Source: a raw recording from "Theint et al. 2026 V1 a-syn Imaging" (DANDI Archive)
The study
Thy1-jRGECO1a mice were injected in primary visual cortex (V1) with alpha-synuclein pre-formed fibrils, which seed aggregates, or a control solution, then imaged awake through a cranial window over the following months. The authors ask how cortical alpha-synuclein pathology affects spontaneous and visually evoked neuronal activity.

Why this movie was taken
It is one of many recordings, here 5 months after injection; the file does not say which injection this mouse got. Awake, head-fixed, upper layers of V1. Left: jRGECO1a fluorescence (calcium indicator, brighter in neurons and their processes when they fire; it does not report aggregates). Right: same field, dF/F against each pixel's 30th percentile in the clip, black 0% to white +62%; faint flickering grain is photon noise. By protocol, gratings drifting in one of 8 directions were shown to the opposite eye for 1 s, with 3 s of gray between; onsets and directions are not in the file. Excerpt of 59.6 s, 150 frames, about 0.4 s apart, each averaging 4 raw frames (10 Hz). Pixels 1.1 µm, each panel about 410 µm wide. Rigidly aligned in plane; motion in depth and bleaching uncorrected. May be rotated or mirrored.

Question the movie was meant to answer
Which cells or processes change in fluorescence during the grating protocol, when, where and how strongly?

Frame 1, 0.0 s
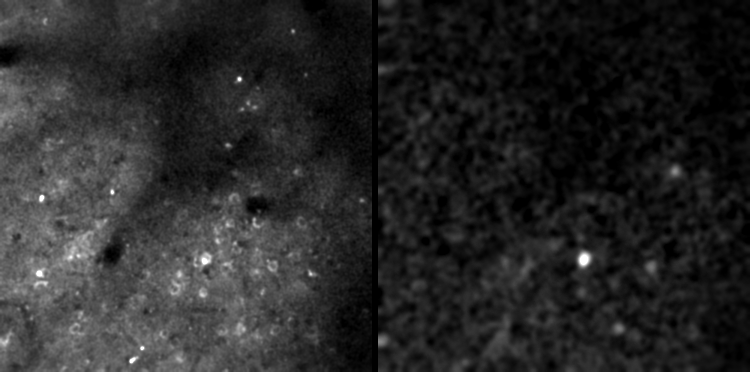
These are excitatory neurons, mostly pyramidal cells in Thy1 lines, in upper V1 of an awake mouse. Many somata appear as rings because jRGECO1a fills the cytoplasm and largely spares the nucleus, and the haze between them is neuropil, the mesh of dendrites and axons. The dark ovals are probably blood vessels passing through the plane, and the broad dim band is probably the shadow of a larger vessel above. Some compact bright spots may be indicator accumulations or lipofuscin; they cannot be read as alpha-synuclein aggregates.

When a neuron spikes, calcium enters through voltage-gated channels and binds the indicator, which brightens quickly and fades over hundreds of milliseconds as calcium is cleared. In mouse V1, many cells prefer particular grating orientations or directions, so each stimulus should recruit a sparse subset. The protocol probes that recruitment, and the study asks whether pathology alters it.

At this moment activity is sparse. One soma in the cell-rich region is at or beyond the top of the +62% scale, consistent with recent burst firing, while at least two ring-shaped neurons nearby and a smaller spot farther off are only modestly raised. The neuropil is near baseline. Without stimulus times, this activity could be evoked or spontaneous.

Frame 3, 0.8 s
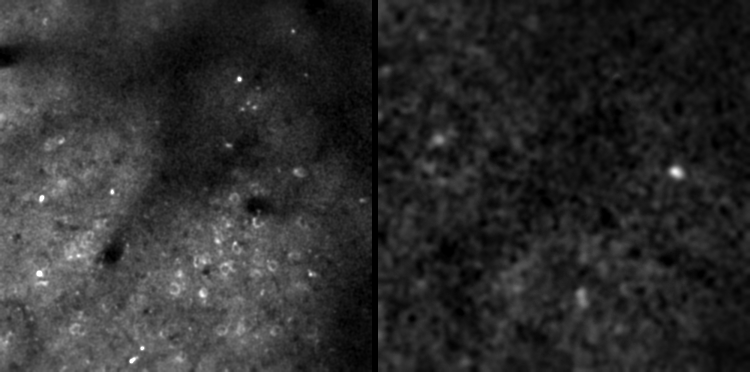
Activity passes from one set of neurons to another. The soma that was saturated at the start falls to a modest level by 0.4 s and is near baseline at 0.8 s, as expected if its burst stopped and calcium was pumped out of the cytoplasm. A neighbour roughly 40 µm away peaks at 0.4 s and is already fading, so it probably fired briefly and later. The more isolated spot noted earlier now looks like a soma and climbs at each step. Since jRGECO1a rises faster than this, that cell probably kept spiking rather than firing once. Another cell, across the dim band, begins to rise at 0.4 s and is modestly active by 0.8 s.

Neighbours rising and falling on different schedules argue against movement in depth as the common cause. Beneath them the neuropil is slightly and evenly raised, by about 8% at 0.8 s on both sides of the band. That could be weak shared input to many dendrites and axons, so a sparse grating response remains possible.

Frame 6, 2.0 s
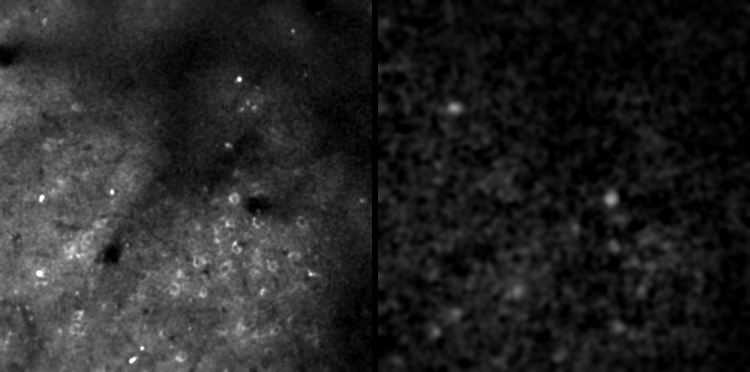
The active set keeps turning over, with single neurons firing briefly while their neighbours stay quiet. The isolated soma's climb ended at 0.8 s. It falls to a modest level by 1.2 s and is at baseline by 2.0 s, where it barely stands out from the neuropil. In other Thy1-jRGECO1a mice the signal halves within about 0.2 s [PMC6181368], so this slower fade probably reflects spiking that tapered off.

At 1.2 s two small spots light up close together in the cell-rich region; one is still detectable at 1.6 s and the other is not. By 2.0 s a ring-shaped soma beside a probable vessel is the strongest responder, and a cell roughly 200 µm away across the dim band has risen with it. Their similar onset could reflect shared visual drive, but two cells without stimulus times cannot separate that from coincidence.

The diffuse signal drops at 1.6 s across the field, and largely recovers within 0.4 s. Compact spots whose brightness does not follow activity keep theirs, so a brief lull in neuropil calcium is likelier than lost focus or dimmer light. Baseline is the 30th percentile, so quiet neuropil is expected to fall below it.

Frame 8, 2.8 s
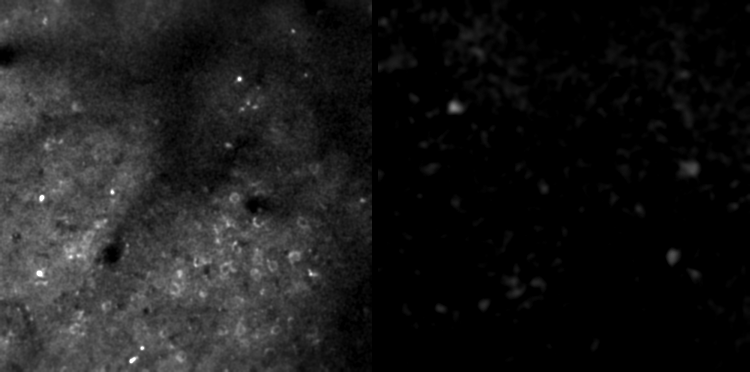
The active set changes again while the neuropil around it goes quiet. The soma beside the vessel loses most of its signal by 2.4 s, which fits the end of a brief burst. At the same time a ring-shaped soma roughly 90 µm away rises and stays raised at 2.8 s, and a smaller cell on the far side of the cell-rich region rises and then weakens. By 2.8 s a faint ring in the shadowed tissue has joined them.

Against these few rises the diffuse signal is about 10% lower than in the surrounding seconds at 2.4 and 2.8 s, while compact spots that do not follow activity hold their brightness. Falling calcium in the mesh of dendrites and axons explains that better than a loss of focus, which should dim sharp structures too. The rise of single somata during the lull is then probably real firing, although a small shift in depth could still help the faint ring appear. The cell across the dim band disappears at 2.4 s and returns at 2.8 s, so it may have fired twice. No shared visual volley is apparent in these two frames.

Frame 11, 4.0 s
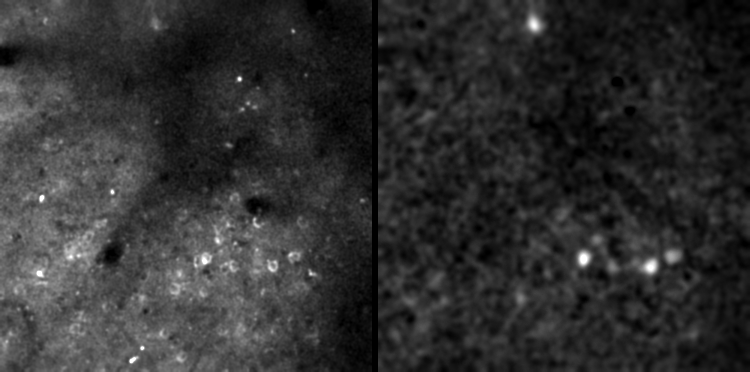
Several neurons in the cell-rich region now fire strongly in sequence, giving the clearest activity so far, and the neuropil rises with them. The ring-shaped neuron that began to rise at 2.4 s saturates at 3.2 and 3.6 s, then fades to an intermediate level by 4.0 s. A different ring, on the other side of the vessel from the soma active at 2.0 s, saturates at 3.2 s and has largely cleared by 4.0 s. A third ring fills in abruptly at 3.6 s and stays strong. It is the soma that was saturated at the start, so it has fired twice about 4 s apart. A fourth, about 75 µm from it, and a distant cell across the dim band join only at 4.0 s.

The neuropil climbs from below baseline at 2.8 s to about 16% above it around these cells at 3.6 s, with a 9% rise across the band. Such a broad, simultaneous lift suggests shared input to many dendrites and axons. In other mice, V1 neuropil responds to gratings more reliably than single somata do [PMC5519560]. The volley could therefore be a grating response of about a second, but a single volley without onset times cannot establish that.

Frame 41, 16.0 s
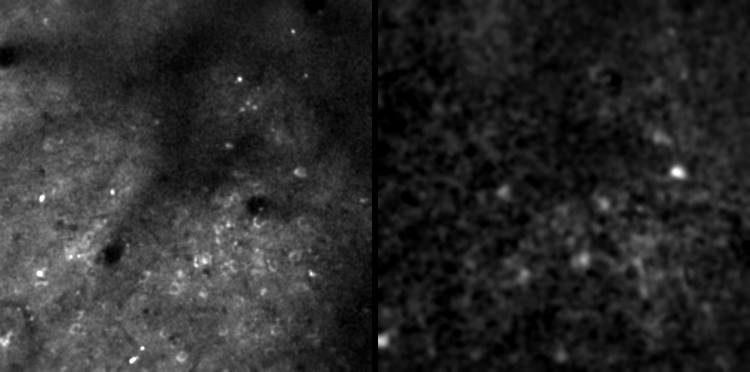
The neuropil now rises and falls repeatedly, about every 4 s, while the firing set turns over within it. It is quiet near 6, 10 and 14 to 15.6 s and raised between, most strongly at 12.8 s, when it is about 15% up on both sides of the band. Compact stable spots hardly change in the quiet phases, so this is probably neuropil calcium rather than focus. The period matches the grating cycle.

Single neurons fire on top of it. A cell across the dim band is active from 4.8 to 5.6 s, and the ring that began rising at 2.4 s flares again at 6.0 s, during a lull. Another cell-rich soma saturates at 10.4 s. The neuron that filled in at 3.6 s is bright again from 11.2 to 14.4 s, much longer than one grating, which suggests sustained or repeated firing. It is undetectable at 15.2 s and returns modestly at 16.0 s. Its strong neighbour from 4.0 s is moderately active from 12.4 to 13.2 s. A structure at the field edge also stays bright through much of this stretch, but it is too cropped to identify.

At 16.0 s, as the neuropil recovers, the isolated soma from 0.8 s saturates abruptly, so it too has fired again.

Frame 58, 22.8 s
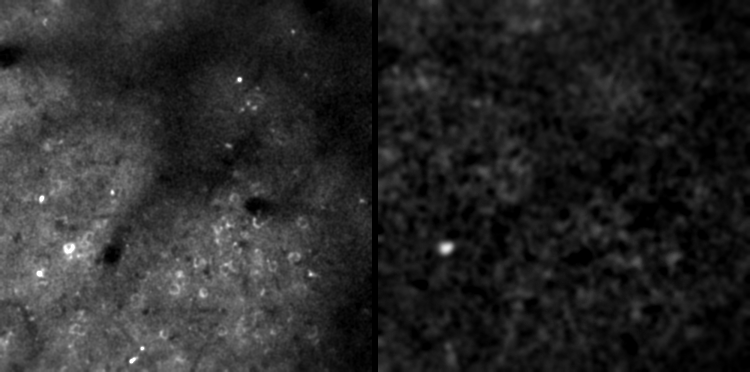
One neuron now fires strongly while almost all its neighbours are quiet, the clearest isolated response of this stretch. This soma, about 45 µm from a probable vessel and across the dim band from the cell-rich region, is barely raised at 22.4 s and near the top of the scale at 22.8 s. Its cytoplasm brightens around a darker nucleus while surrounding tissue rises only a few percent, so calcium entry during a burst is likelier than refocusing.

The soma that saturated at 16.0 s is still strong at 16.4 s and has cleared by about 17 s. The structure at the field edge lasts through 19.2 s and is gone by 20.0 s. An elongated profile by the same vessel then peaks at 20.4 s and fades, perhaps a dendrite. Two cells in the cell-rich region are modestly active around 21.2 to 22.4 s.

The neuropil keeps its roughly 4 s rhythm at low amplitude. It is raised by 5 to 10% near 17 s and from 19.6 to 21.2 s, and at or below baseline near 18 and 22 s. Somatic firing is weak in these cycles, so the neuropil may be reporting input that recruits few neurons in this plane.

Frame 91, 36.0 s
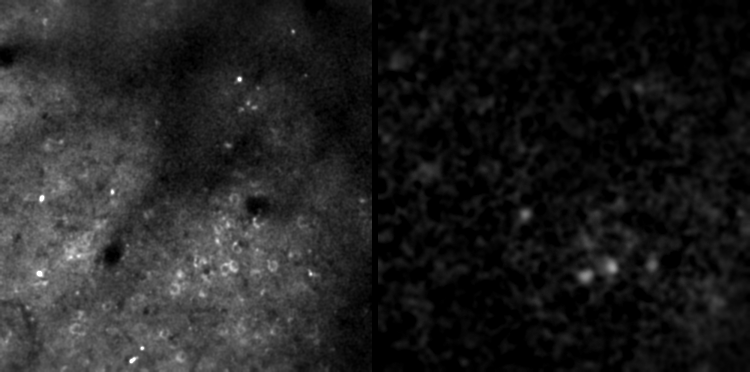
Firing returns to the cell-rich region in volleys about 4 s apart. Several somata there are active from 23.2 to 24.4 s, including the neuron that filled in at 3.6 s. A broader volley follows at 27.2 to 28.0 s: a neuron beyond the vessel at the end of the dim band and the distant cell seen at 4.0 s both saturate, several cell-rich somata rise, and neuropil lifts by about 10 to 18% across the field. A loose group fires at 32.0 to 32.4 s and another at 33.2 s as neuropil lifts again.

Between volleys, near 26, 30 and 34 s, the diffuse signal falls by 6 to 10% while compact stable spots keep their brightness, so neuropil calcium is probably falling. At 34.8 s single neurons rise during such a lull, which shows that somata do not simply follow the neuropil.

By 36.0 s a small cluster is modestly active. Two somata about 30 µm apart are the strongest, and a ring-shaped neuron some 45 µm from them is weaker. A small spot at the margin of the dim band, possibly a soma or a process, is raised from 35.6 s. The neuron strong at 22.8 s is at baseline. Volleys repeated at the grating interval make visual drive likely, although no onset times confirm it.

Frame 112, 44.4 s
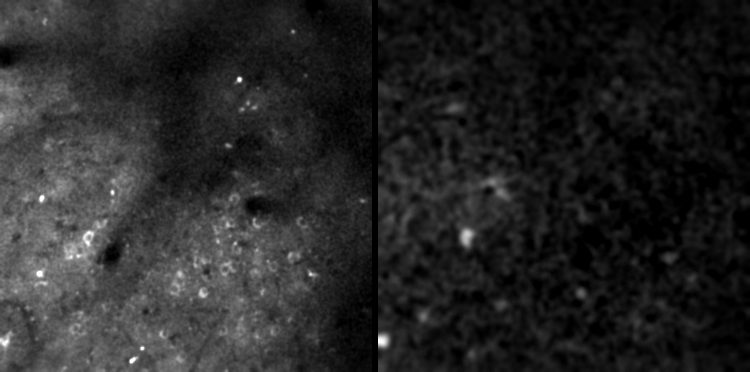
Activity has spread to the tissue across the dim band, where one soma fires strongly as the neuropil around it brightens. This ring-shaped neuron, about 30 µm from the probable vessel, saturates at 44.0 s and is still strong at 44.4 s, while the surrounding neuropil falls most of the way back. At 44.0 s the neuropil there is about 19% above baseline but only 6% in the cell-rich region. Streak-like processes, probably dendrites, brighten with it. Local input shared by many processes would explain this patch, though a small depth shift could add to it.

Earlier, from 37.6 to 40.0 s, the neuropil stays at or below baseline while several cell-rich neurons fire. The neuron that filled in at 3.6 s is active from 38.8 to 40.0 s and its strong neighbour from 39.6 to 40.4 s. The soma seen fading at 0.8 s then saturates at 40.8 to 41.2 s, stays strong through the lull at 41.6 s and is weakly raised again at 44.4 s. Somatic firing and neuropil calcium therefore separate here, and the usual 4 s neuropil rise is barely visible near 40 s. It returns across the field at 43.2 s. The field-edge structure is bright from 37.2 to 41.6 s and again from 43.2 s, longer than any single grating.

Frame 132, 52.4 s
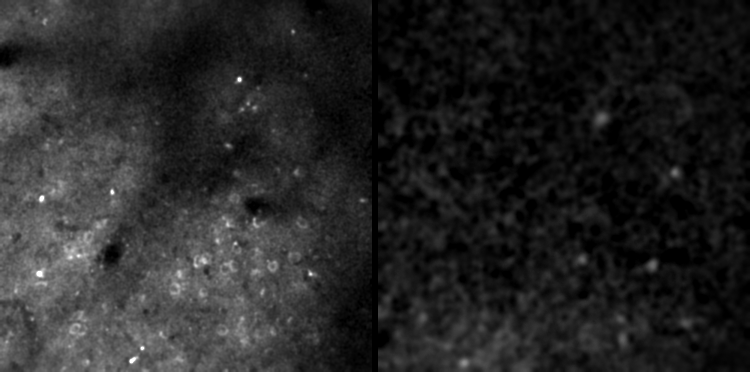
Firing has returned to the cell-rich region in further volleys near 48 and 52 s. After a lull at 45.6 to 46.4 s, the neuron that filled in at 3.6 s fires at 47.2 s. Two other somata are strong at 47.6 s together with the distant cell seen at 4.0 s, and neuropil over the shadowed tissue rises by about 20%. A ring-shaped neuron is then moderately raised at 48.4 and 48.8 s, quiet by 51.2 s, near saturation at 52.0 s and modest again by 52.4 s, a fast fall that fits calcium clearance after a short burst. A soma about 65 µm away is also bright at 52.0 s and nearly gone by 52.4 s. Two spots in or near the shadowed tissue last longer, one of them the isolated soma from 0.8 s, though low baseline fluorescence inflates dF/F there. A lone cell-rich soma saturates at 45.2 s, just before the lull.

From 49.6 to 50.8 s the diffuse signal falls again, by about 10%, while compact stable spots hold theirs, so the neuropil is probably quiet. The bright profile at 50.0 to 50.4 s is the ring-shaped neuron that began rising at 2.4 s, and its rise is probably real firing. The soma strong at 44.4 s is only weakly raised at 48.8 s, and the field-edge structure fades by about 47 s.

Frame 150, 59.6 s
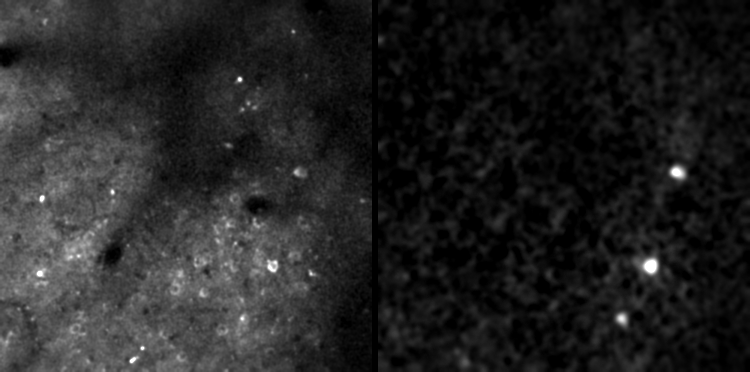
The same few cell-rich neurons fire repeatedly at about 4 s intervals, in step with the neuropil, making a grating-linked response likely. The ring-shaped neuron that peaked at 52.0 s is rising at 55.6 s, saturated at 56.0 s, fading through 57.2 s and saturated again at 59.6 s. With its activity near 48.4 s, that makes four episodes about 4 s apart. A soma about 65 µm away also fires at 56.0 s and 59.6 s, but is already raised at 58.4 s. The isolated soma from 0.8 s rises at 59.2 s and saturates at 59.6 s. Not every burst keeps this time: the ring on the cell-rich side of the vessel, strong at 3.2 s, fires alone at 53.2 s. Repeats across changing directions could mean broad tuning; direction records would be needed to decide.

Neuropil peaks at 55.2 s, falls by about 10% from 57.6 to 58.8 s and is recovering at 59.6 s. Such rises and falls have recurred since the start, and compact stable spots barely change in the troughs, so neuropil calcium is the best explanation. The saturated cells at 59.6 s stand far above that recovery.

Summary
Pyramidal neurons take up calcium when they spike, jRGECO1a brightens, and the signal fades as calcium is cleared. Firing stayed sparse: small, changing groups of somata fired while most neighbours stayed near baseline. Most episodes lasted about a second.

The whole field followed a cycle of almost exactly 4 s. Diffuse neuropil signal rose and fell by about 10%, with troughs near 2, 6, 10, 14 to 15 s and so on to 58 s. Neuropil varied together on both sides of the dim band. Compact spots that do not follow activity barely changed, so the troughs are probably quiet neuropil rather than lost focus.

The same cells returned. One cell-rich soma fired at 0.0, 3.6, 11–14, 24, 28, 39, 47 and 56 s, with weaker episodes between. Another ring recurred near 48, 52, 56 and 59.6 s. The isolated soma near the shadowed margin was active at 0.8, 13, 16.0, 52.0 and 59.6 s. Across the dim band, single somata were strong at 22.8 and 44.0 s.

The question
Largely answered for which, when and where. The cells are mainly a few cell-rich somata, the isolated margin soma and a few cells across the dim band. Many exceed +62%, so their peaks are clipped. Neuropil changes far less in size, but more regularly.

Somata were active about two and a half times as often in the second around each multiple of 4 s as in the middle of the cycle, even after surrounding neuropil was subtracted. Other grating clips also carry a 4 s component, including one from the same mouse; two clips made before a black screen do not. Visual drive is therefore likely, although some bursts fall outside the cycle. Without onsets and directions, exact latency and tuning cannot be established, and nothing here can be assigned to alpha-synuclein.

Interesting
1. Neuropil follows the 4 s cycle more faithfully than any single soma. In other mice, V1 neuropil also responds to gratings more reliably than somata [PMC5519560]. Blood volume can mimic such signals [PMC12119086], but dimming by blood should scale sharp structure as much as neuropil, and sharp structure changed only about a quarter as much. Screen light should add equally everywhere, whereas the change scaled with tissue brightness. I am fairly confident that neuropil calcium dominates; small contributions from blood or focus remain possible. Stimulus times and an activity-independent second channel would separate them.

2. One cell-rich soma stayed bright from 11.2 to 14.4 s, far longer than its other episodes and into a neuropil trough. It may have fired persistently, perhaps from a change in arousal or raised excitability. I am fairly sure of the duration, but not the cause. Faster imaging with spike inference, compared between fibril- and control-injected mice, would test it.

3. At 44.0 s neuropil across the dim band rose by about 19% around one firing soma, but by only 6% in the cell-rich region. This could be local input, perhaps retinotopic or favouring one direction. I am unsure, because it happened once at this strength. Retinotopic mapping and repeated, timed stimuli would show whether the patch recurs.

